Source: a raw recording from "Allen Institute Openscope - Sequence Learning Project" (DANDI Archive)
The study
Head-fixed mice on a running wheel passively watch three 2 s greyscale natural movie clips (A, B, C) while a multi-plane two-photon microscope images four visual cortical areas at two depths each. Random-order sessions come before and after training with the fixed sequence A-B-C. The collection was made to ask whether cortical neurons come to predict a learned sequence, and whether this is common to several areas.

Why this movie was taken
It is one excerpt of many, not chosen for its content. Awake male mouse 703100 (143 days old, Cux2-CreERT2;Camk2a-tTA;Ai93), three earlier training sessions on record, 39 min into a random-order session. Primary visual cortex, 179 µm deep, single plane. GCaMP6f in upper-layer excitatory neurons brightens when a cell fires. Left: fluorescence. Right: the same field as dF/F against each pixel's median in this clip, 0% black to +95% white; decreases are not shown and flickering speckle is noise. Pixels 1.21 µm; 161 frames over 59.58 s, about 0.37 s apart, each averaging 4 raw frames; smoothed, motion-corrected. Clips and grey screen follow back to back; grey starts at -1.2, 8.8, 18.8, 22.8 and 56.9 s. The mouse runs throughout (3 s means 13-27 cm/s).

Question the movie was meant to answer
Which cells change in brightness, when, and is there any consistent relation to clip identity, grey screen or running?

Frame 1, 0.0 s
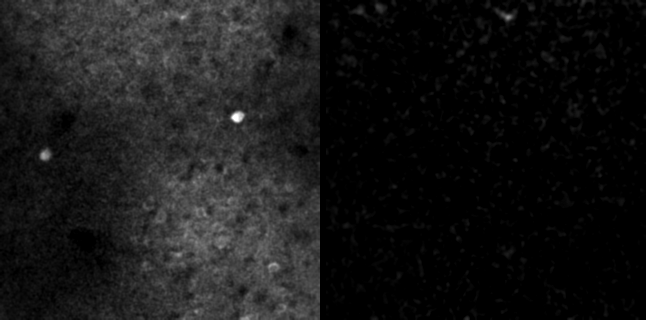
This is a sheet of upper-layer excitatory neurons in the primary visual cortex of a running mouse. Inputs from the thalamus and from other cortical cells depolarize them. When a neuron spikes, calcium enters through voltage-gated channels and binds GCaMP6f, which brightens within tens to hundreds of milliseconds and fades more slowly, so each averaged frame blurs individual spikes into a transient. In other work, upper-layer neurons fire sparsely and selectively to natural movies, and running often raises their gain. The test here is whether particular cells follow a clip, the grey screen or running; because the clip order is random, the trained sequence cannot reliably predict the next one.

The population is mostly quiet now, 1.2 s after grey began. Resting neurons appear as faint rings, since the indicator fills cytoplasm and is largely excluded from nuclei, and the dark patches between them are probably vessels and unlabelled cells. Only a small structure at the tissue's upper edge stands clearly above its own median, perhaps a neuron or process that is active or still decaying from earlier firing. Two compact somata are intensely bright yet show no increase in dF/F, so their brightness is sustained, probably from heavy indicator expression with filled nuclei rather than from firing now.

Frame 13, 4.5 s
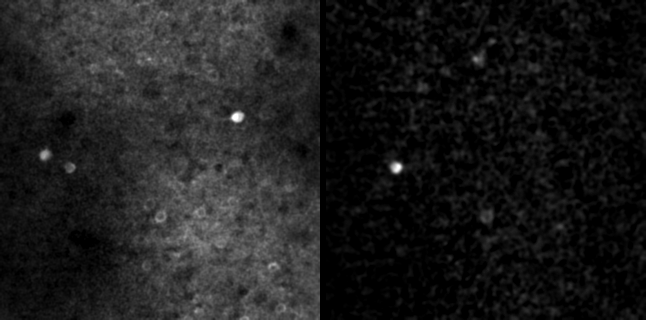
Different neurons fire in brief turns rather than as one lasting group. If grey, like the clips, lasts 2 s, the first clip began near 0.8 s and the second near 2.8 s. The structure active at the start is back at baseline by 0.7 s, and by 1.5 s a handful of scattered neurons have brightened. Most fade by 2.2 s. One central neuron is active at 3.0 s, a soma at the upper edge flares strongly at 3.7 s and is gone by 4.5 s, when a soma beside the dimmer steadily bright cell lights up instead. Such a turnover suits neurons with different receptive fields and feature preferences, each probably spiking when its feature passes, although spontaneous firing could look similar.

The diffuse signal between somata also rises from about 3.0 s, perhaps from axons and dendrites in the neuropil, though a small focus shift could mimic it. The mouse runs throughout, so running alone does not explain this order, and one pass cannot establish clip preference.

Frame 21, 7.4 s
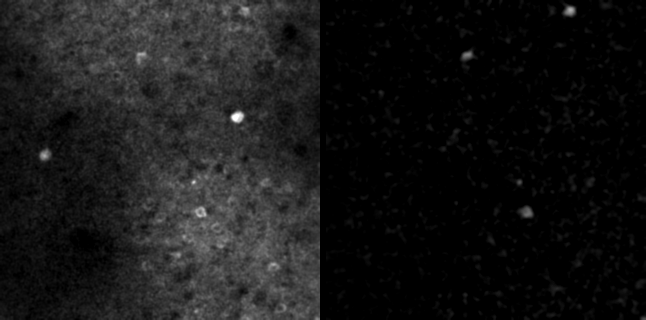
The neurons keep taking brief turns, with a lull and then a fresh group that starts as the clip ends. The soma beside the dimmer steady cell loses most of its signal within one frame, by 4.8 s, so its firing probably stopped abruptly and calcium was quickly extruded and buffered. A lower soma flares at 4.8 s, as a small upper structure already active at 4.5 s peaks, and both are gone by 5.6 s. A different lower soma brightens by about half at 6.0 s, and at 6.3 s nothing stands clear of noise.

At 6.7 s about five neurons fire together, including a soma near the lower edge and two at the upper edge. That frame spans the switch at 6.8 s, so a last scene or the switch itself could drive them. By 7.1 s they have faded and a central neuron brightens as a clear ring, its cytoplasm filled with calcium-bound GCaMP6f around an excluded nucleus. At 7.4 s an upper cell and one at the top edge join. Both were also active at 1.5 s. The stimulus log gives clip A from 0.8 and 6.8 s, so both times lie 0.6-0.7 s into the same clip, the first hint of a stimulus-locked repeat. Diffuse signal ends lower, although the mouse is still running.

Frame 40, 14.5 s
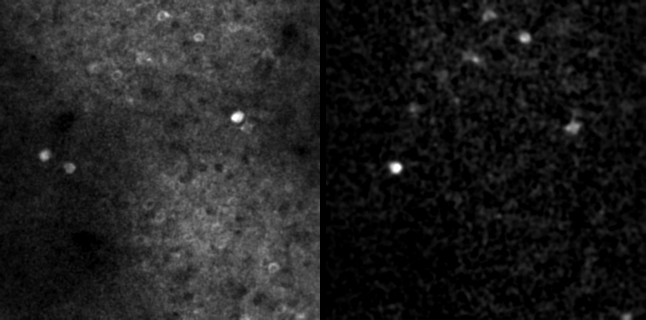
Grey screen does not silence these neurons. The population is nearly quiet at 8.6 s, at the end of the last clip, yet from 9.3 s, 0.5 s into grey, a central soma and an upper neuron fire strongly, both saturating the dF/F display at some pixels by 9.7 s. Clip offset, the luminance change or spontaneous bursting could drive them. Both stay active through grey, and by 11.2 s, after the next clip began at 10.8 s, the central soma is back near baseline while the upper neuron remains elevated, more dimly. A different neuron just below it is active at 12.3 s and a central one at 13.0-13.4 s, so turnover continues.

At 14.5 s a larger group joins in and diffuse signal rises, probably from neuropil, though focus could contribute. The soma beside the dimmer steady cell is bright again, at the same place as at 4.5 s. Both times fall 1.7 s into a clip, and the stimulus log lists both clips as C, so this neuron may prefer one late scene of C. It stayed silent through the A and B clips between them. Two repeats are suggestive, though too few to establish it.

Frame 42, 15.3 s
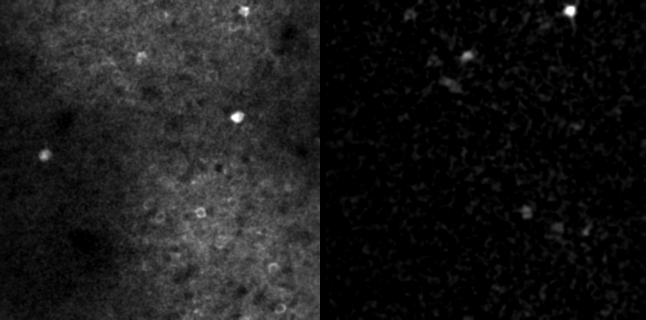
The active group turns over again as the next clip begins at 14.8 s. The soma beside the dimmer steady cell drops to a weak signal at 14.9 s and is gone by 15.3 s, so its strong firing probably ended before or near the switch. Its calcium then seems to be cleared within about two frames. The diffuse rise falls away with most of the 14.5 s group, so that recruitment was brief.

By 15.3 s a soma at the upper edge flares from near baseline, with a faint thin extension that is probably a proximal dendrite also loaded with calcium. This same cell brightened more weakly at 1.5, 7.4 and 11.2 s, each time 0.3-0.7 s into clip A, and the clip now showing is A again. Four of four A clips point to an early scene in A driving it, with a response whose size varies between passes. An upper soma also strengthens, as it did in two of those three earlier A clips, while a small bright spot beside it fades, and a lower-central neuron brightens weakly. The mouse runs throughout, so running alone still does not explain which neurons take turns.

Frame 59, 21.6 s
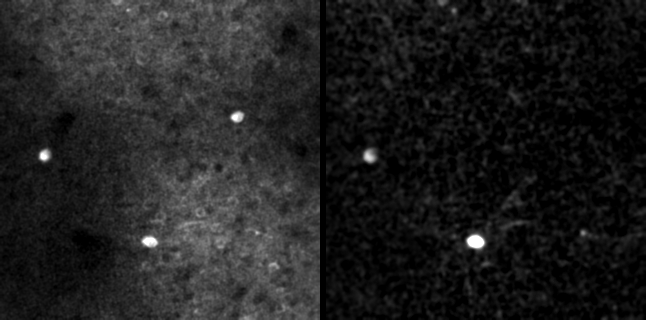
The neurons now go through another lull and then fire a few at a time, across clip B, grey and into the next B. The 15.3 s group is almost gone by 16.4 s. At 17.9 s, about 1.1 s into B, a neuron near the tissue's edge flares and a lower soma brightens weakly. Several upper neurons and diffuse neuropil-like signal rise at 18.6 s, around the end of B. From 19.4 s, 0.6 s into grey, an upper neuron flares with a short process. It is the cell that fired through the grey at 8.8 s, so it may respond to the screen going blank.

The dimmer bright soma begins to rise at 19.7 s and fires strongly by 20.1 s, late in grey, with calcium extending into a thin process, probably a dendrite. Its high baseline therefore does not make it a static cell. It was flat at 4.5 and 14.5 s, so those flares belong to its separate neighbour.

By 21.6 s it is decaying, while the lower soma saturates dF/F, about 0.8 s into the new B. It also brightened 1.1-1.2 s into the two earlier B clips, at 6.0 and 17.9 s, so a scene in B may drive it. Thin processes nearby brighten too, possibly its dendrites.

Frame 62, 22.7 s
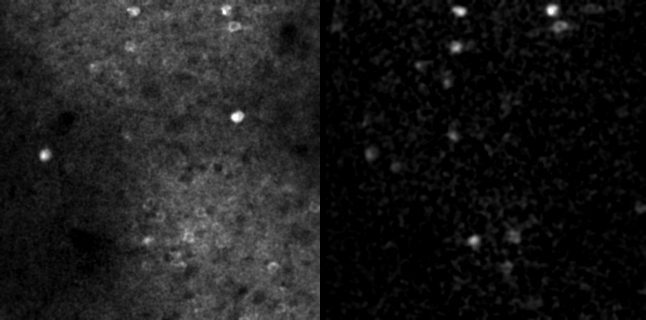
The population passes from one dominant cell to a broader group as the clip ends. The lower soma stays strongly lit until 22.3 s, then falls to about half by 22.7 s, so its burst has probably ended. Its thin processes fade first, as expected of dendrites, whose high surface-to-volume ratio helps pumps extrude calcium quickly.

The dimmer bright soma declines more gradually, still elevated about 2 s after its flare, whereas its neighbour cleared within about two frames. Heavy indicator buffering or continued weak firing could explain the slower fall.

An upper neuron fires briefly around 22.0 s, a soma at the upper edge flares at 22.3 s, and several more join at 22.7 s, some as cytoplasmic rings. The 22.3 s flare precedes grey, but the 22.7 s frame spans the switch at 22.8 s, so the later recruits could be driven by a last scene or by the clip's end. At least two upper neurons in this group were also active at 18.6 s, and one of them at 6.7 s. All three times are ends of clip B, followed once by A and twice by grey. The group therefore seems to follow the end of B rather than the onset of grey.

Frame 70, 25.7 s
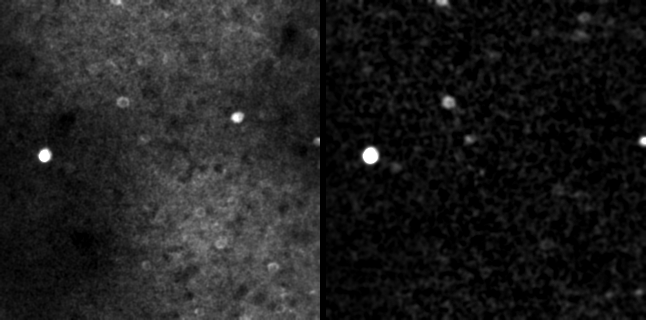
The late-clip group falls silent in grey while the dimmer bright soma fires its strongest burst so far. Most of the group is gone by 23.8 s, 1 s into grey, when this soma flares. By 24.2 s calcium fills dendrites radiating from it, probably because back-propagating spikes opened their calcium channels. Fewer dendrites remain visible at 24.6 s and none by 25.3 s, yet the soma still saturates dF/F at 25.7 s. This supports fast dendritic extrusion alongside slow clearance from a large, heavily buffered soma and probably its indicator-filled nucleus, though continued firing could contribute.

This is its second grey flare, after 20.1 s. It was flat through the grey from 8.8 s and in the tail of the opening grey, so a grey preference is not established. An upper neuron gives the steadier link: active from 23.8 to 24.9 s and faded by 25.3 s, it is the cell that also fired in the greys starting at 8.8 and 18.8 s, and it has been quiet apart from those bursts and their decay. An off-response or release from the clip's drive could explain it. At 25.7 s, 0.9 s into clip C, other neurons join, including a cytoplasmic ring and bright cells at the field's edges.

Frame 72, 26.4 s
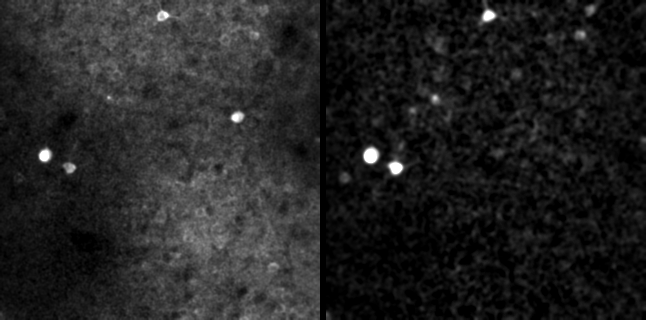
The neighbour of the dimmer bright soma now fires, clearly as a separate neuron beside it. It is barely above baseline at 25.7 s, a bright crescent of cytoplasm at 26.1 s and saturated in dF/F by 26.4 s, with a faint process, so calcium probably built up over several spikes. This falls about 1.6 s into the clip, close to the 1.7 s of its flares at 4.5 and 14.5 s, and all three clips are C. Three of three C clips at matching delays strengthen the case for one preferred late scene.

The dimmer bright soma stays saturated beside it, so clearance is slow or firing continues.

The ringed neuron fades by 26.4 s, as do the cells at the field's edges, while a soma near the upper edge jumps from baseline to saturation within one frame, its short processes also loaded. It sits about 100 µm from the upper-edge cell that fires early in clip A, so it is another neuron. It was also weakly active at 14.5 s, at the same late point of C, though a small rise at 16.0 s came during A.

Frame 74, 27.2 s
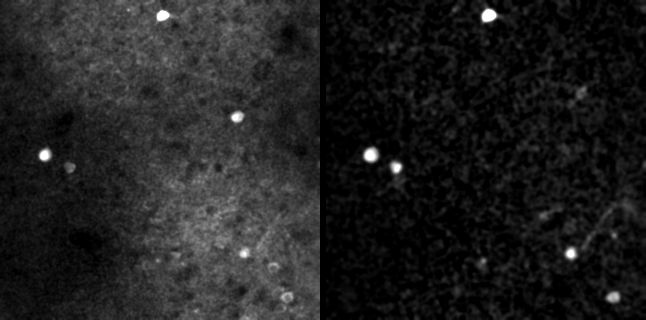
The active group changes again around the probable clip switch at 26.8 s. A lower neuron jumps from baseline to saturated dF/F by 26.8 s, too close to the switch to assign to either clip, and it is slightly dimmer by 27.2 s. A second lower neuron lights up as a cytoplasmic ring only at 27.2 s, about 0.4 s into the new clip, so new visual input could drive it. Two faint central cells active at 26.8 s are already gone.

A long thin process near the first lower neuron becomes clearer as that soma dims. It is probably a dendrite or axon, but the two do not visibly join, so it may belong to another cell.

The upper-edge soma strengthens while its short processes peak at 26.8 s and mostly fade, again fitting faster dendritic clearance. The neighbour declines across the switch, which suits a late-scene response but does not establish it. The dimmer bright soma stays strongly elevated beside it.

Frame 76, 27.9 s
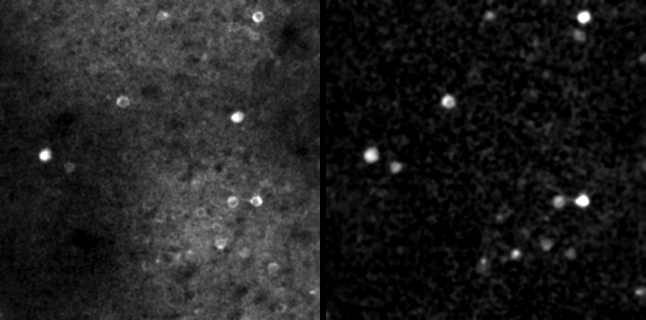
The lower neurons stop firing, and a different, more widespread group takes over about 1 s into the clip. The first lower neuron falls from saturated dF/F to a faint remnant by 27.6 s, and the second lower ring and the long process vanish. Drops this fast fit GCaMP6f after short bursts, whereas the neighbour of the dimmer bright soma is still fading 1.5 s after its flare, so it probably fired more or longer. The upper-edge soma fades too.

A second upper-edge neuron appears as a cytoplasmic ring at 27.6 s and saturates by 27.9 s, so its firing probably continues. This cell also fired at 3.7, 13.8 and, weakly, 25.7 s, each time 0.9-1.0 s into clip C, and the clip now is C again. By 27.9 s an upper ringed neuron and two adjacent lower somata have also switched on; the ringed neuron is the one active at 25.7 s, at the same point of the previous C. These repeats make common visual drive the likelier cause for those two cells, while the lower pair has no earlier match. A thin process bridges the pair, probably a dendrite of the brighter cell; it is no evidence of a synapse between them. The dimmer bright soma is slightly weaker, as expected if its calcium is clearing slowly.

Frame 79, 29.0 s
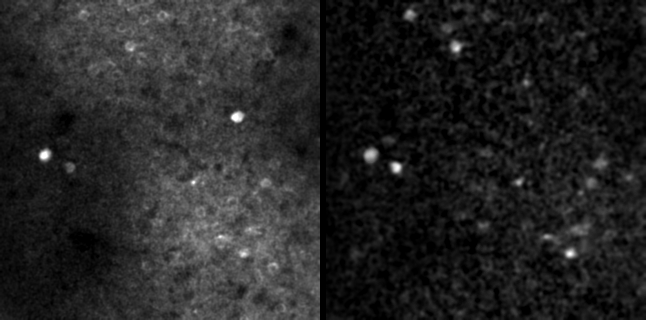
The neighbour of the dimmer bright soma fires again late in a clip. Half faded at 27.9 s, it saturates dF/F by 28.3 s, stays there at 28.7 s and is slightly dimmer by 29.0 s. That is about 1.5 s into the clip, its fourth flare at a delay of 1.5-1.7 s. It was silent at the end of an A clip at 8.6 s and shows at most a faint rise at the end of B at 22.7 s. The stimulus log shows clip C twice in succession here, so its two flares 2 s apart fit one preferred scene rather than a broader preference.

The dimmer bright soma keeps dimming gradually, as expected of slow calcium clearance.

The widespread group proves brief: the upper ring and the weaker lower soma go first, then the brighter one and the upper-edge neuron. A neuron on the other side of the dimmer bright soma flares at 28.7 s, having brightened weakly at 26.8 s, near the end of the previous C. The first lower soma rises by 28.7 s, around the switch at 28.8 s; it also fired at 4.8 and 26.8 s, both just as C ended, so the end of C may drive it. By 29.0 s two upper neurons have joined.

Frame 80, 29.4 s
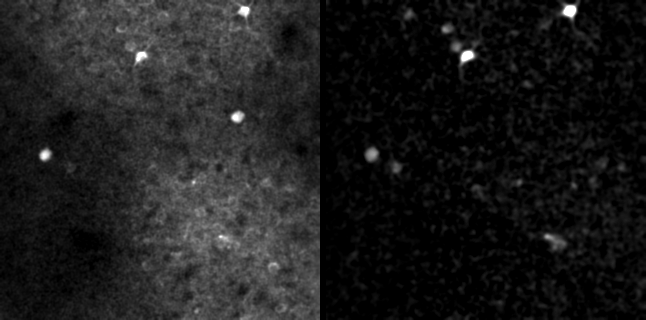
Two upper neurons fire hard about 0.6 s into clip A, as most of the group active around the switch falls away. Both saturate dF/F within one frame, and thin processes on each are loaded too, probably dendrites invaded by back-propagating spikes. One lies right beside an upper neuron that is now fading, so it is a separate cell; it also fired 0.5-0.7 s into A at 1.5, 7.4 and 15.3 s. The other is the upper-edge soma that flared with a thin extension at 15.3 s and, more weakly, early in the three A clips before that. It has now responded 0.3-0.7 s into all five A clips, so an early scene in A probably drives it.

The first lower soma drops from bright to baseline in one frame, so its burst was brief. The neighbour of the dimmer bright soma is now only weakly elevated, so its firing has probably stopped with the late scene of C. Diffuse signal falls as well, as after the switch to A at 14.8 s, suggesting less neuropil activity, though focus could contribute.

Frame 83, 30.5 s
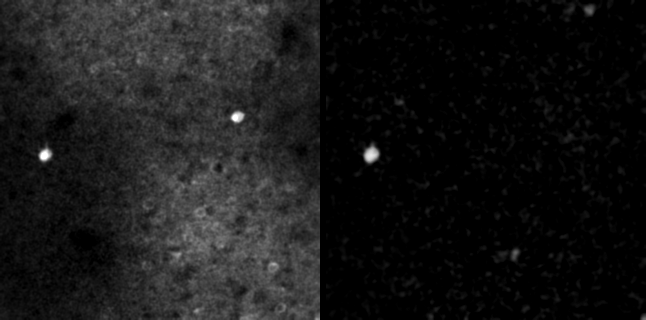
The dimmer bright soma fires again, now during a clip, which shows that grey is not required for its firing. Its calcium had been clearing slowly since the grey flare and is lowest at 30.2 s, then jumps within one frame at 30.5 s, about 1.7 s into clip A. A short stub on the soma, probably a proximal dendrite, brightens with it, which favours fresh spikes.

Its neighbour is near baseline by 30.2 s and stays silent at the 1.5-1.7 s delay when it flared in all four C clips. The clip here is A, so its preferred scene is absent.

The two upper neurons dim sharply by 29.8 s and are almost gone by 30.5 s, so their bursts were brief. A separate soma about 25 µm from the upper-edge one peaks at 30.2 s. It also rose 1.3-1.5 s into the four earlier A clips, at 2.2, 8.2, 12.3 and 16.0 s. At least three cells therefore sit close together there, two following different moments of A and one following C. Elsewhere the population is nearly quiet, although the mouse still runs.

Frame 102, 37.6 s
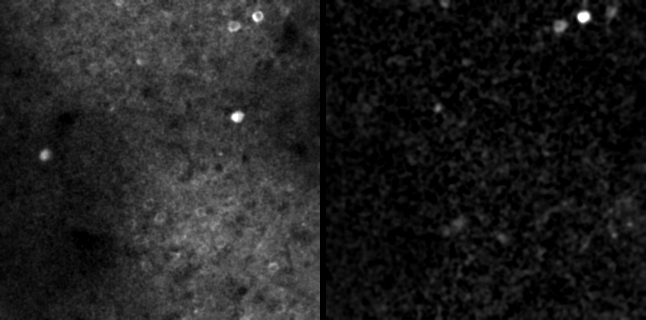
The neurons keep taking turns through two pairs of B and C clips with no grey between them, and several now repeat. The dimmer bright soma falls by half about 2 s after its 30.5 s burst and is near baseline by 35 s, with no clear new burst, which supports slow calcium clearance.

The lower soma that dominated at 21.6 s saturates dF/F again at 31.7 s and fires once more at 35.7 s, both 0.9 s into B, so it has now fired in all five B clips at 0.8-1.2 s. Another lower neuron joins it only at 31.7 s. As B ends at 32.8 s, the central neuron and the upper-edge cell seen at earlier B endings fire with a ringed neuron.

At 33.9 s, 1.1 s into C, the upper ring, the second upper-edge neuron and the adjacent lower pair reappear, a weaker copy of the 27.9 s group. The neighbour lights up at 34.3 s and saturates at 34.6 s, its fifth flare late in C, and is silent late in the following B. The population is almost quiet at 35.4 s, so a clip onset need not recruit neurons. At 37.6 s, 0.8 s into C, the second upper-edge neuron saturates again beside a weaker ring.

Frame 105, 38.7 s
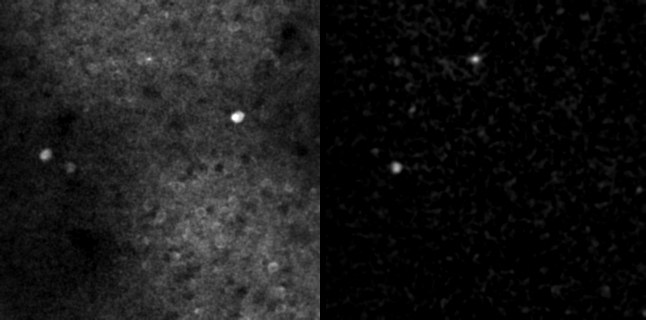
The neighbour of the dimmer bright soma fires again late in clip C. It is at baseline at 38.0 s, a bright cytoplasmic ring by 38.4 s and slightly dimmer by 38.7 s. That is about 1.6 s into the clip, its sixth flare at this delay. Sixteen clips have now run, and it has flared in all six C clips and shown at most faint rises in the five A and five B clips. Such reliability fits a late scene in C crossing its receptive field, whatever came before. The dimmer bright soma stays at baseline, so the neighbour's signal is not spillover.

The rest of the turnover is brief. The two upper ringed neurons lose most of their signal within one frame, so their bursts were short. A lower soma flares at 38.0 s and is gone by 38.7 s. Around the switch at 38.8 s, a small upper structure brightens with faint thin branches, probably a neuron's dendrites. It was also lit at 4.8 and 14.5 s, late in C or as C ended, so the outgoing clip is its likelier driver.

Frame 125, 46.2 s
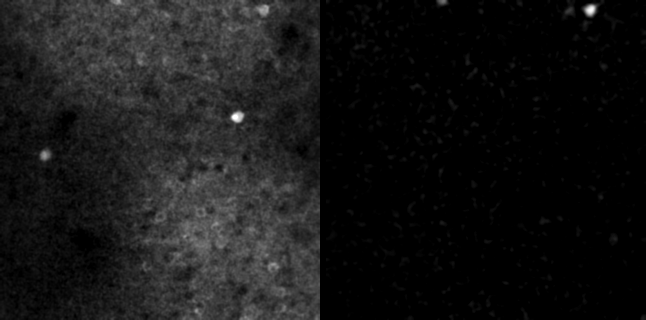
The neurons are sparsely active through clips A, A, C and A, and the strongest firing comes from a tight cluster at the upper edge that divides these clips between its members. One cell there brightens at 41.3 s and again at 45.4 s, 0.5-0.6 s into A, its usual delay. A soma about 19 µm away saturates dF/F at 43.6 s, 0.8 s into C, and is quiet by 45.1 s. A third, also beside it, brightens at 42.1 s and strongly at 46.2 s, 1.3-1.4 s into A. The steady cells have not shifted, so these are three neurons with different preferred scenes. A ringed neuron near the lower edge also fires at 39.1 and 41.3 s, early in both A clips.

The neighbour of the dimmer bright soma is back at baseline by 39.8 s and silent late in all three A clips. It brightens at 44.3 s, 1.5 s into C, more weakly than before, its seventh flare in seven C clips. The dimmer bright soma shows no new burst. Diffuse signal is higher during C, at 43.2-45.1 s, then falls in A. It was also high in earlier C clips and low late in A, so neuropil driven by the clip explains it better than focus.

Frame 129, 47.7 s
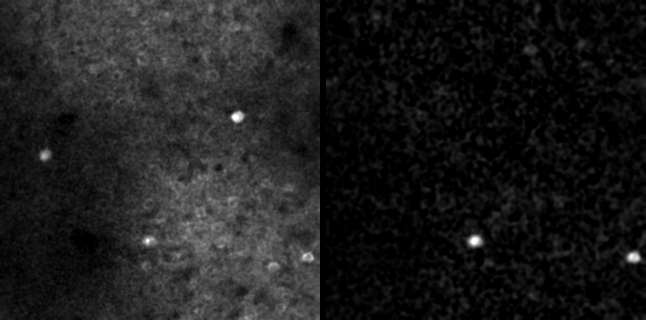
The population passes through another lull across the switch at 46.8 s, then two widely separated lower neurons fire together about 0.9 s into clip B. The upper-edge soma falls from strong activity to a weak remnant by 46.5 s and is gone by 46.9 s, so its burst was brief and stopped before the switch.

One lower soma is faintly elevated at 47.3 s and saturated at 47.7 s, as if an initial spike or two led into a burst. It is the cell that fired at 6.0, 17.9, 21.6, 31.7 and 35.7 s, so it has now fired 0.8-1.2 s into all six B clips, with a size that varies several-fold. A scene about a second into B probably drives it. The other, near the field's edge, jumps from baseline within one frame and was not active in the earlier B clips; the neuron lit with this soma at 31.7 s lay elsewhere. Its near-coincidence may be chance.

The neighbour of the dimmer bright soma is silent at 46.5 s, late in A, as its preference for C predicts. Diffuse signal rises at 47.7 s, as in the middle of other B clips, probably from neuropil.

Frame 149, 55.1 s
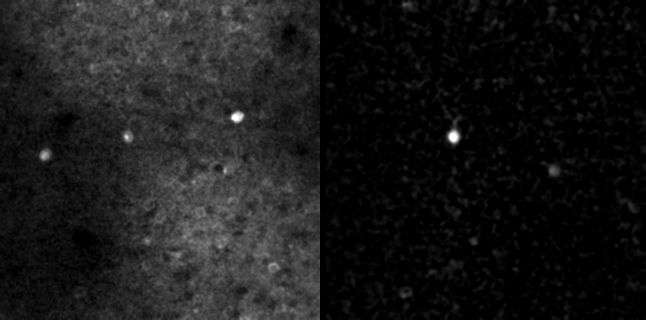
The neurons still fire a few at a time, and the lower soma keeps its place in clip B. It is quiet by 48.8 s, saturates dF/F at 51.8 s and again at 53.6 s, about 0.9 s into two successive B clips, and fades in between and by 55.1 s. It has now fired 0.8-1.2 s into all eight B clips. Its edge partner of 47.7 s stays silent both times, so that pairing was not a shared response. This reliability argues for visual drive by one scene rather than spontaneous bursts.

The neighbour of the dimmer bright soma is a cytoplasmic ring at 50.3 s and brighter at 50.6 s, 1.5-1.8 s into C, its eighth flare in eight C clips, and it is silent at 52.5 s, late in B. The upper ring also fires at 49.9 s, 1.1 s into C, as in three earlier C clips.

One central neuron fires at 48.8-49.2, 52.9 and 54.7-55.1 s, with the same thin process, probably a proximal dendrite. Each time a B clip is ending, as in its earlier, weaker responses, so a last scene or the offset of B drives it whether B or C follows. The population is nearly quiet at 51.4 s.

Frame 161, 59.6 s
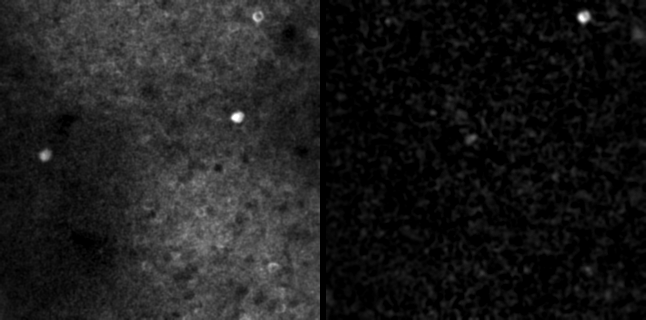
The neighbour of the dimmer bright soma fires late in clip C once more, and grey then brings in other neurons rather than silence. The neighbour is at baseline at 55.9 s, rising at 56.2 s and saturates dF/F at 56.6 s, about 1.7 s into the clip, before grey begins. By 57.3 s it is almost gone, and it stays silent through grey. It has now fired late in all nine C clips whose late phase was shown.

The dimmer bright soma shows no burst in this grey, which weakens any grey preference of its own. The upper neuron active from 57.3 to 58.1 s is the one that fired in the greys from 8.8, 18.8 and 22.8 s. It has now responded within about a second of every grey onset shown, after A, B or C alike, and not after switches between clips, which fits a response to the blank screen. Several more neurons join at 58.1-58.5 s, perhaps spontaneously, as most did not fire in earlier greys.

By 58.8 s most have faded while a cell at the field's edge brightens. At 59.6 s, 0.7 s into C, the second upper-edge neuron fires strongly as a cytoplasmic ring, its usual place in that clip. Turnover during continuous running again means running alone does not select the active cells.

